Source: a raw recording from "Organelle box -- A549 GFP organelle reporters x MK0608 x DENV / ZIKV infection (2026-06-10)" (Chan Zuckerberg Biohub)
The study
Live A549 human lung adenocarcinoma cells carry one GFP organelle marker and one mCherry virus reporter, and are imaged in 3D every 6 h on a spinning-disk confocal. Wells are uninfected or infected with the virus matching the reporter, and receive MK-0608 (an inhibitor of viral genome replication) or its solvent DMSO.

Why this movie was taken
It is one of 9 fields of the uninfected, DMSO-treated well 03, the control for the drug and Zika virus wells; nobody chose it for what it shows. Top left: GFP-TOMM20 (mitochondrial outer membrane). Top right: label-free phase, one plane. Bottom left: mCherry pAL17, a ZIKV translocation sensor; from general knowledge, such sensors are anchored in the endoplasmic reticulum and move into the nucleus once cut by the viral protease. Bottom right: merge, GFP green, mCherry magenta. Four frames, at 0, 6, 12 and 18 h after the first; 0.352 µm per pixel. GFP is a maximum projection that may not span the whole cell depth; fluorescence is reduced in size, gamma 0.7, fixed contrast, and the brightest parts can saturate. Bleaching, drift and focus are uncorrected. Cells can move, divide or detach unseen between frames.

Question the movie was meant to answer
Without virus or drug, how do the mitochondria, the sensor's distribution and the cells themselves look over 18 h, and does anything change?

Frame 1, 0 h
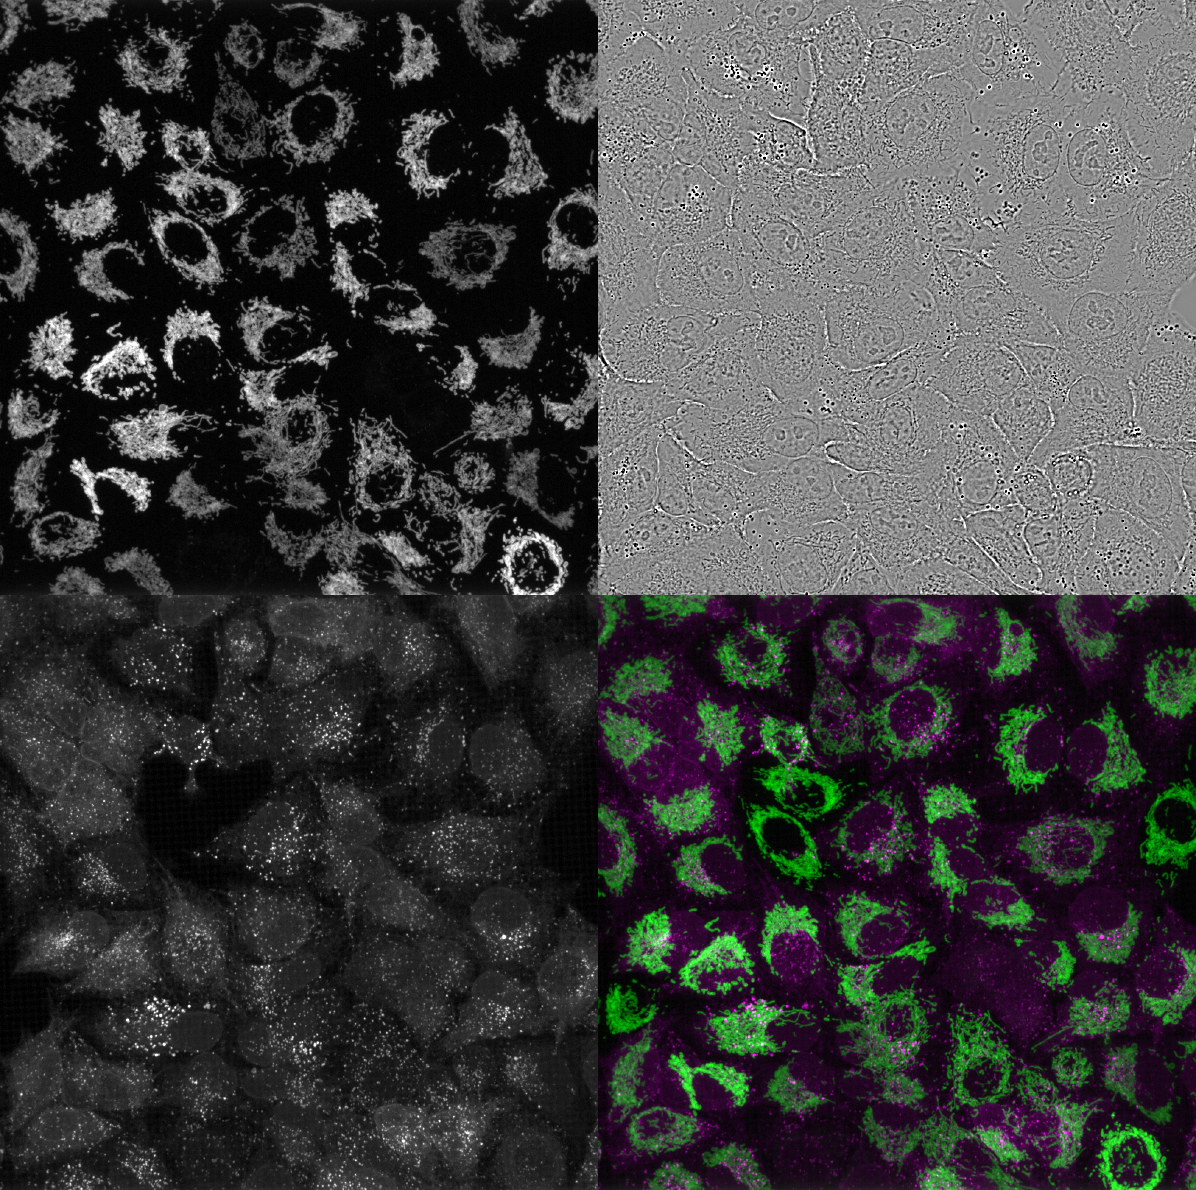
These A549 lung epithelial cells form a nearly confluent, spread monolayer, seen at rest as the baseline for the drug and Zika wells. TOMM20 sits in the mitochondrial outer membrane, where it receives proteins for import, so its GFP fusion outlines the mitochondria. They are mostly short to medium tubules packed around the nucleus or to one side of it, with a few fragments toward the edges. This is a normal, microtubule-supported arrangement, with no sign of general fragmentation. Brightness differs greatly between neighbours, probably because expression varies.

The Zika sensor is normally held on the ER until viral protease frees it to enter the nucleus. Here, without protease, it gives a diffuse cell-body signal plus many puncta, often near the nucleus. The puncta may be lysosomes, where mCherry resists digestion, or aggregates; no marker distinguishes them. Several nuclei are as bright as their cytoplasm or slightly brighter, so some nuclear signal exists without infection. A few cells have mitochondria but almost no sensor: the dark patch at upper left is occupied by such non-expressers and is not a gap.

Phase shows intact nuclei with nucleoli, and dense granules that are probably lipid droplets. The next 18 h test whether this state holds.

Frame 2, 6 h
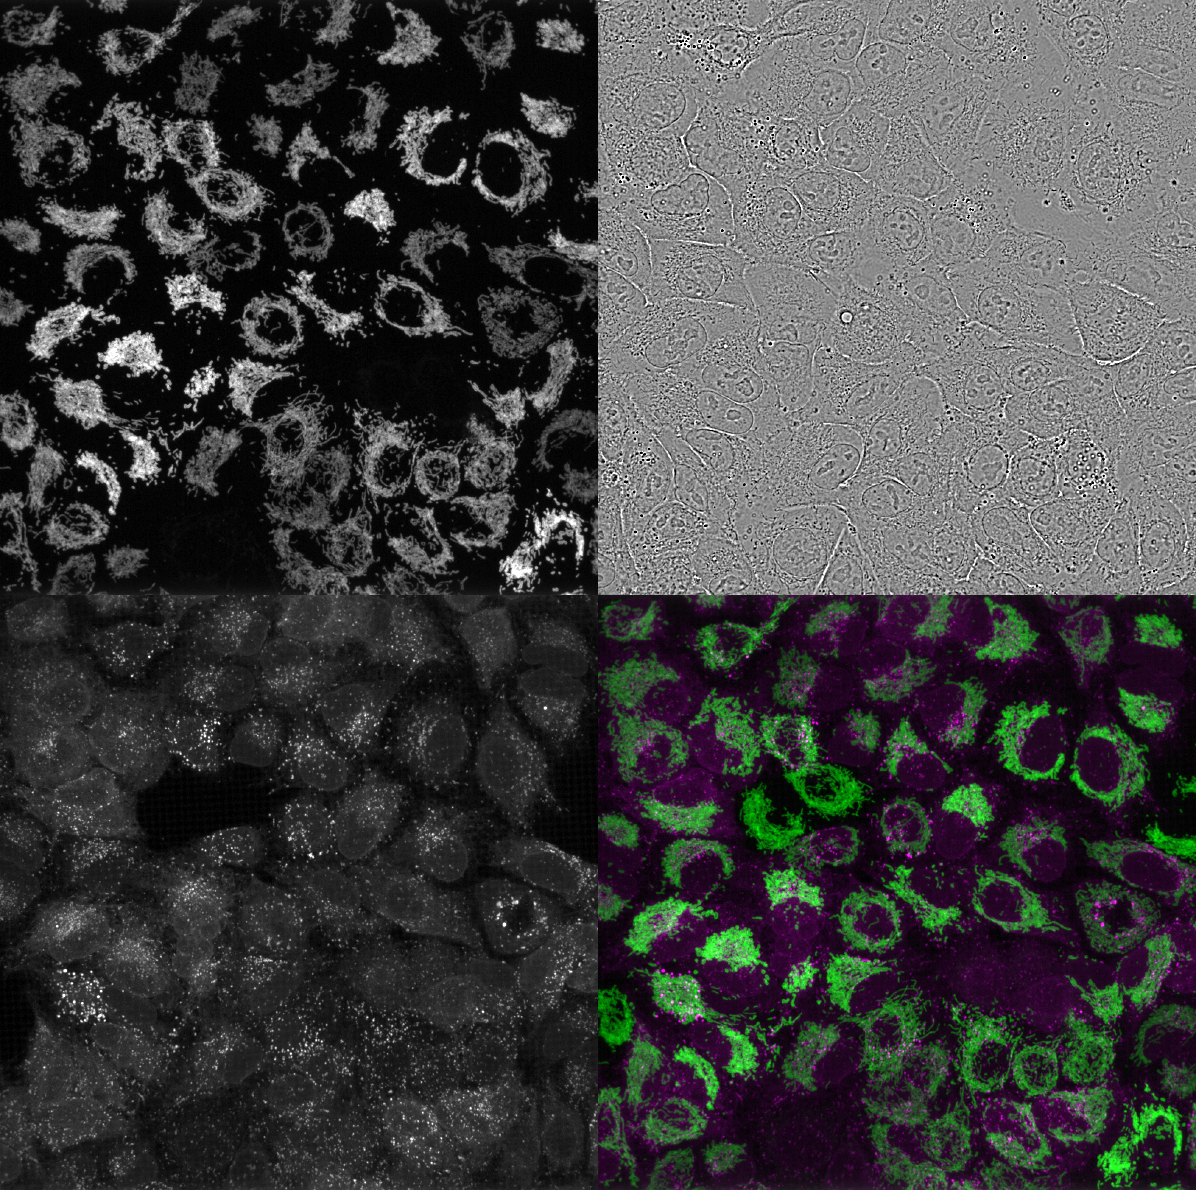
The monolayer is dividing as well as reshaping. One cell at the right appears to be in mitosis: at 0 h it had a clear nucleus with nucleoli, and now it has neither. A central patch excludes the sensor, probably condensed chromosomes after nuclear envelope breakdown. Large sensor puncta ring this patch and mitochondria spread around the cell, so the clustering fits mitotic repositioning rather than new accumulation. The brightest TOMM20 cell, one ring around a large nucleus at 0 h, is now two abutting cells with separate nuclei and a boundary between them. Their equally bright mitochondria suggest daughters of an unseen division; some mitochondria are short pieces, which division could also explain.

The two sensor-poor cells stay in contact, one with its mitochondria swept into a crescent. Motors on microtubules, nuclear movement and spreading probably cause such repacking. Most mitochondria remain tubular, so there is no general fragmentation.

The sensor shows no general move into nuclei, as expected without viral protease. Its puncta persist. Dense granules look less prominent in phase, but a focus change could do that, so lipid loss cannot be inferred.

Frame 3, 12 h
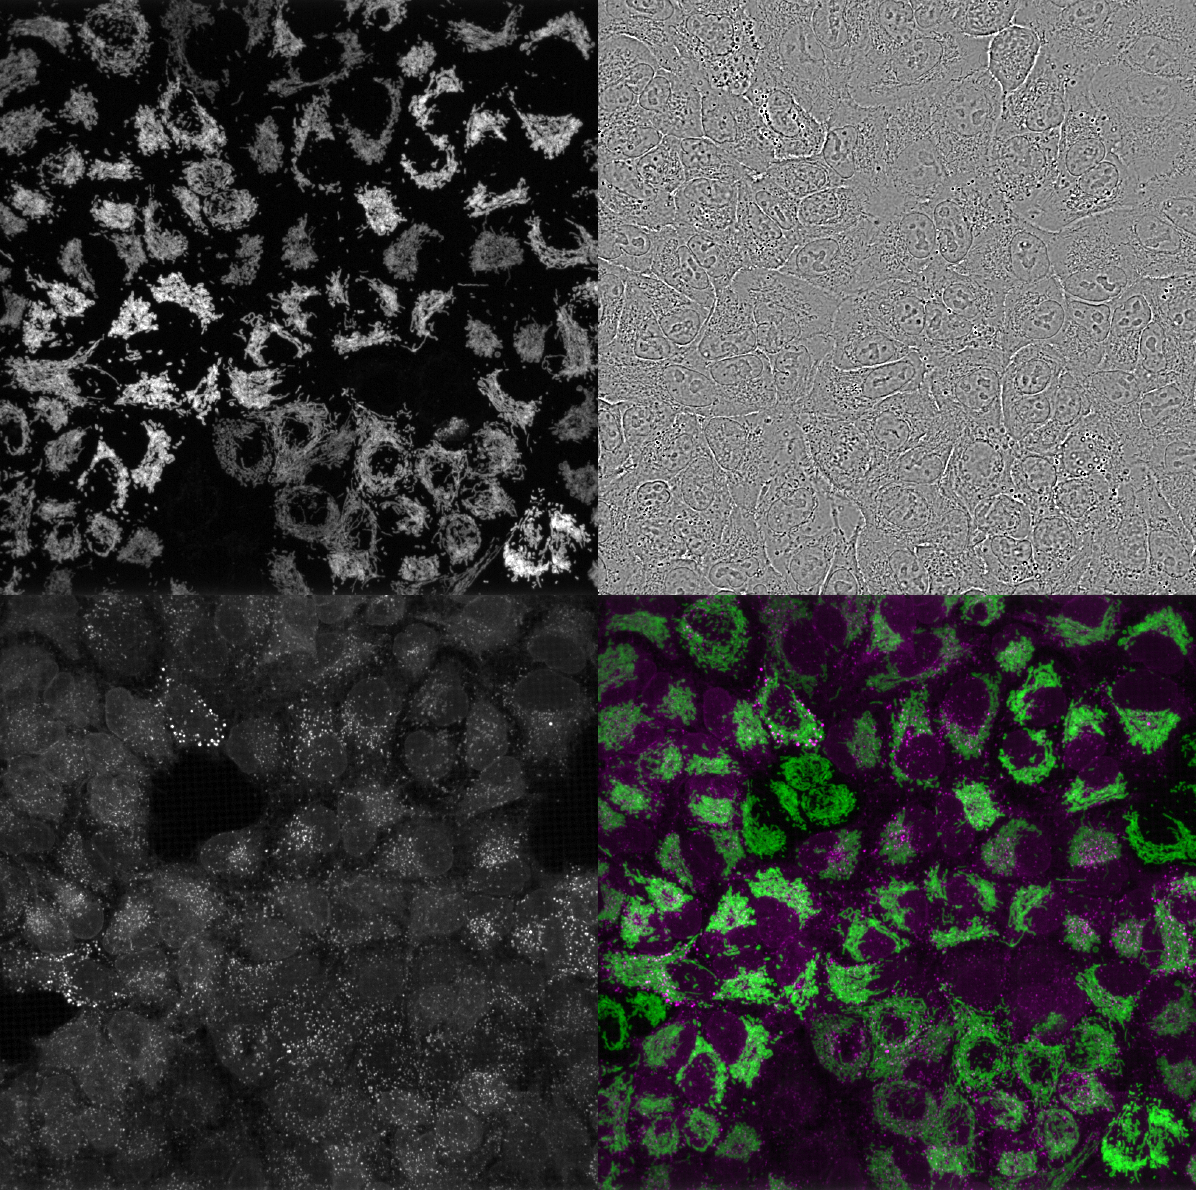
Proliferation continues and the layer is becoming crowded. The cell that seemed mitotic at 6 h has been replaced by two adjoining cells, each with a nucleus with nucleoli, a compact mitochondrial mass and a cluster of sensor puncta, so it very probably divided and shared out both. The sensor-poor island held two cells at 6 h and now holds four mitochondrial masses: a small abutting pair, and two masses on the outer sides of two narrow, parallel nuclei. Both cells probably divided and passed on the lack of sensor; these divisions went unseen. Another cell, near the lower centre, has lost its clear nuclear outline; its mitochondria encircle a centre with a small sensor-poor patch, which suggests mitosis. Mitochondria more often form compact masses beside the nucleus, which fits smaller daughters and crowding. Tubules remain visible, and the brightest TOMM20 pair stays attached, with short pieces around its main masses.

The sensor shows no general shift into nuclei. Most cells keep fine puncta. A contracted, granule-rich cell beside the island still carries large, bright puncta along its margin, as it has since 0 h; lysosomal accumulation or aggregation could explain them.

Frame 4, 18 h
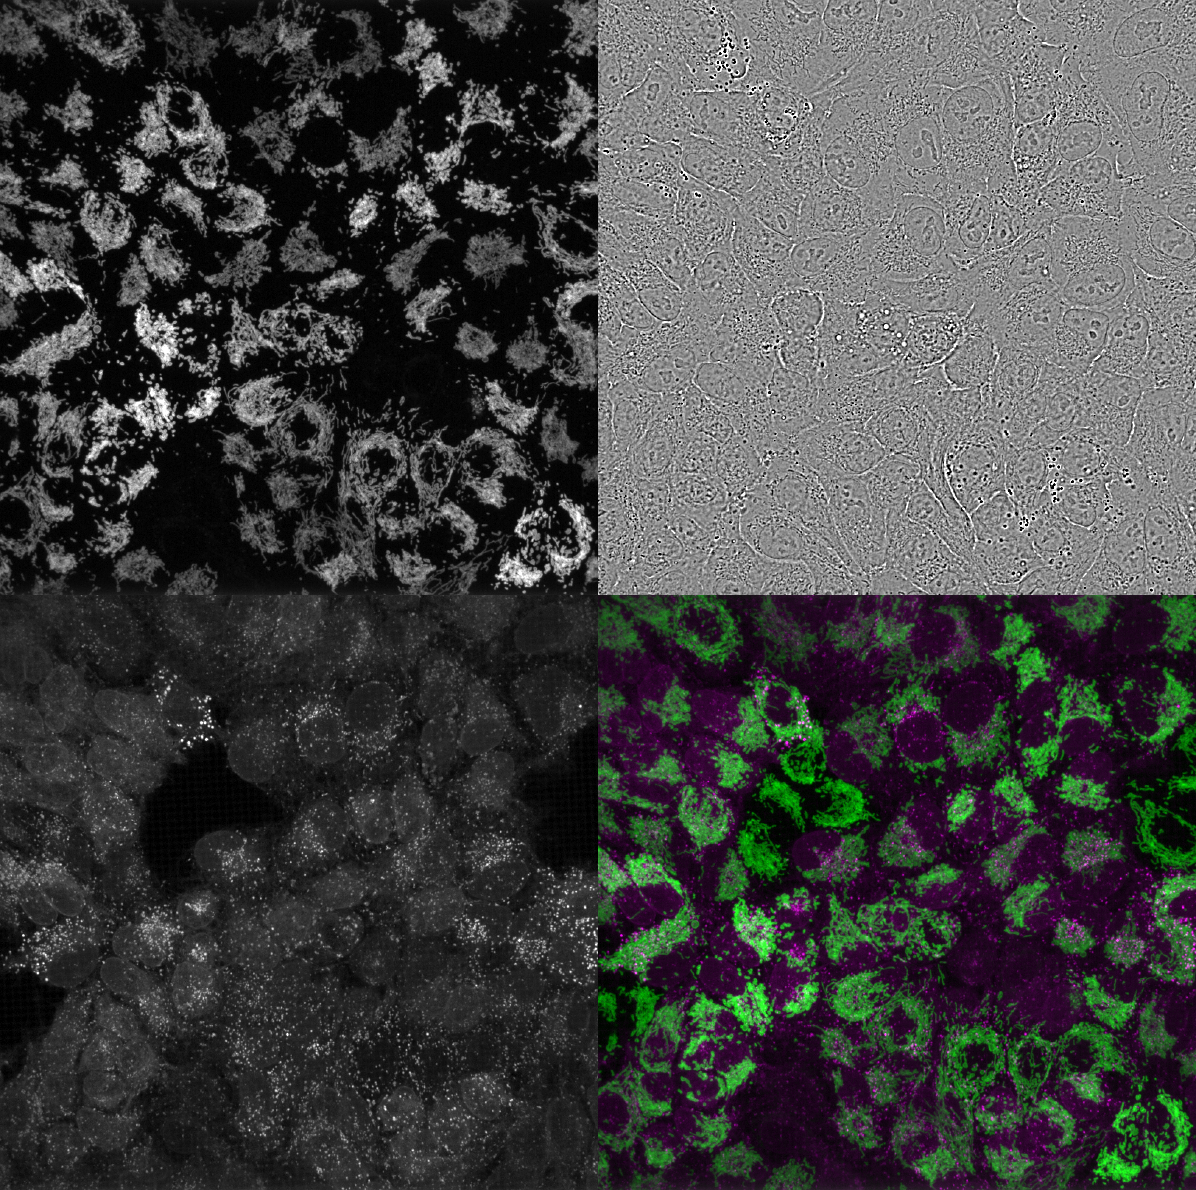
The monolayer stays attached and is now clearly more crowded: by eye, roughly 96 nuclei against 67 at 0 h, many in close pairs, so proliferation is the main change. Left of centre, two small rounded cells abut. Each has a compact cluster of sensor puncta, and short, scattered mitochondrial pieces lie around them. They are probably daughters of a recent division, because mitochondria fragment for mitosis and elongate again as it ends (PMC8595210); local stress is the alternative. Below them, strongly TOMM20-positive mitochondria that formed an arch are irregular chunks, with no clear cause. Beside the rounded pair, a vacuolated cell has mitochondria in an open mesh, probably displaced by the vacuoles, which suggests local stress. Most neighbours keep tubules.

The sensor-poor island still holds four mitochondrial masses. Its small abutting pair has apparently separated, one partner with a broad crescent of mitochondria, which fits daughters respreading.

The sensor still shows no general nuclear shift. The granule-rich cell keeps its large puncta, with no sign that they are shrinking. As a control, this well shows that division, local fragmentation and sensor puncta occur without virus or drug.

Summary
In uninfected A549 cells, TOMM20-GFP marks the mitochondrial outer membrane. No viral protease is present to cut the ZIKV sensor, which should therefore stay on the ER. At 0 h the cells form a nearly confluent layer, with mostly tubular mitochondria around or beside their nuclei. The sensor is diffuse, with many puncta and some nuclear signal. The main change is proliferation: by eye, nuclei rise from roughly 67 at 0 h to 96 at 18 h. By 6 h the brightest TOMM20 cell has become two abutting cells, and another cell appears mitotic, without a visible nucleus and with a sensor-free centre; by 12 h two cells occupy its place. The sensor-poor island goes from two mitochondrial masses at 6 h to four at 12 h, probably by two unseen divisions. Mitochondria become more compact as cells crowd. At 18 h short mitochondrial pieces surround two rounded, abutting cells that have probably just divided; cells below show chunky mitochondria and one neighbour is vacuolated. Most of the layer stays attached and tubular. The sensor never shifts generally into nuclei.

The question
The movie answers it largely. Without virus or drug, cells stay attached, move and divide, so the layer becomes denser. Mitochondria stay mainly tubular, repack from cell to cell, become compact in more cells from 12 h, and are short or scattered in a few, several of them probable products of division. The sensor keeps its diffuse-plus-punctate pattern in all four frames, although some nuclei match or exceed their cytoplasm from the start. In a Zika-infected DMSO field, by contrast, many nuclei become sensor-bright by 12 to 18 h, so this sensor can report entry and its absence here is informative. Six-hour gaps hide divisions and make identities uncertain; cells also cross the field's edges, so the count is not a division rate. Uncorrected bleaching and focus prevent conclusions from modest brightness changes.

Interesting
1. Marker loss is patchy and independent. The island keeps TOMM20 without sensor, and apparently passes this on through division, while cells right of centre and at lower left have sensor but almost no TOMM20, in all frames. Heritable silencing or mixed integration could explain this. I am confident of the pattern, not the cause. Sorting and regrowing these cells, then measuring transgene copies and transcripts, would test it.

2. Puncta are nearly absent from sensor-poor cells, so most probably contain sensor rather than autofluorescent material. The cell with large puncta beside the island is also rich in phase-dense granules, and carries both from 0 h to 18 h, which suggests stable lysosomal build-up. I am moderately sure of the first point, less of the second. LysoTracker or LAMP1, with sensor-free controls, would test both.

3. Much of the conspicuous fragmentation accompanies probable division: short pieces appear in the brightest cell when it becomes two and around the rounded pair at 18 h. Mitochondria are known to fragment for mitosis and re-elongate as it ends (PMC8595210). The vacuolated cell and the chunky mitochondria at 18 h may instead reflect local stress or marker overload. Confidence is moderate for division, low for stress. A DNA marker with faster imaging, and a membrane-potential dye, would separate these. Scoring fragmentation in infected wells should exclude dividing cells.

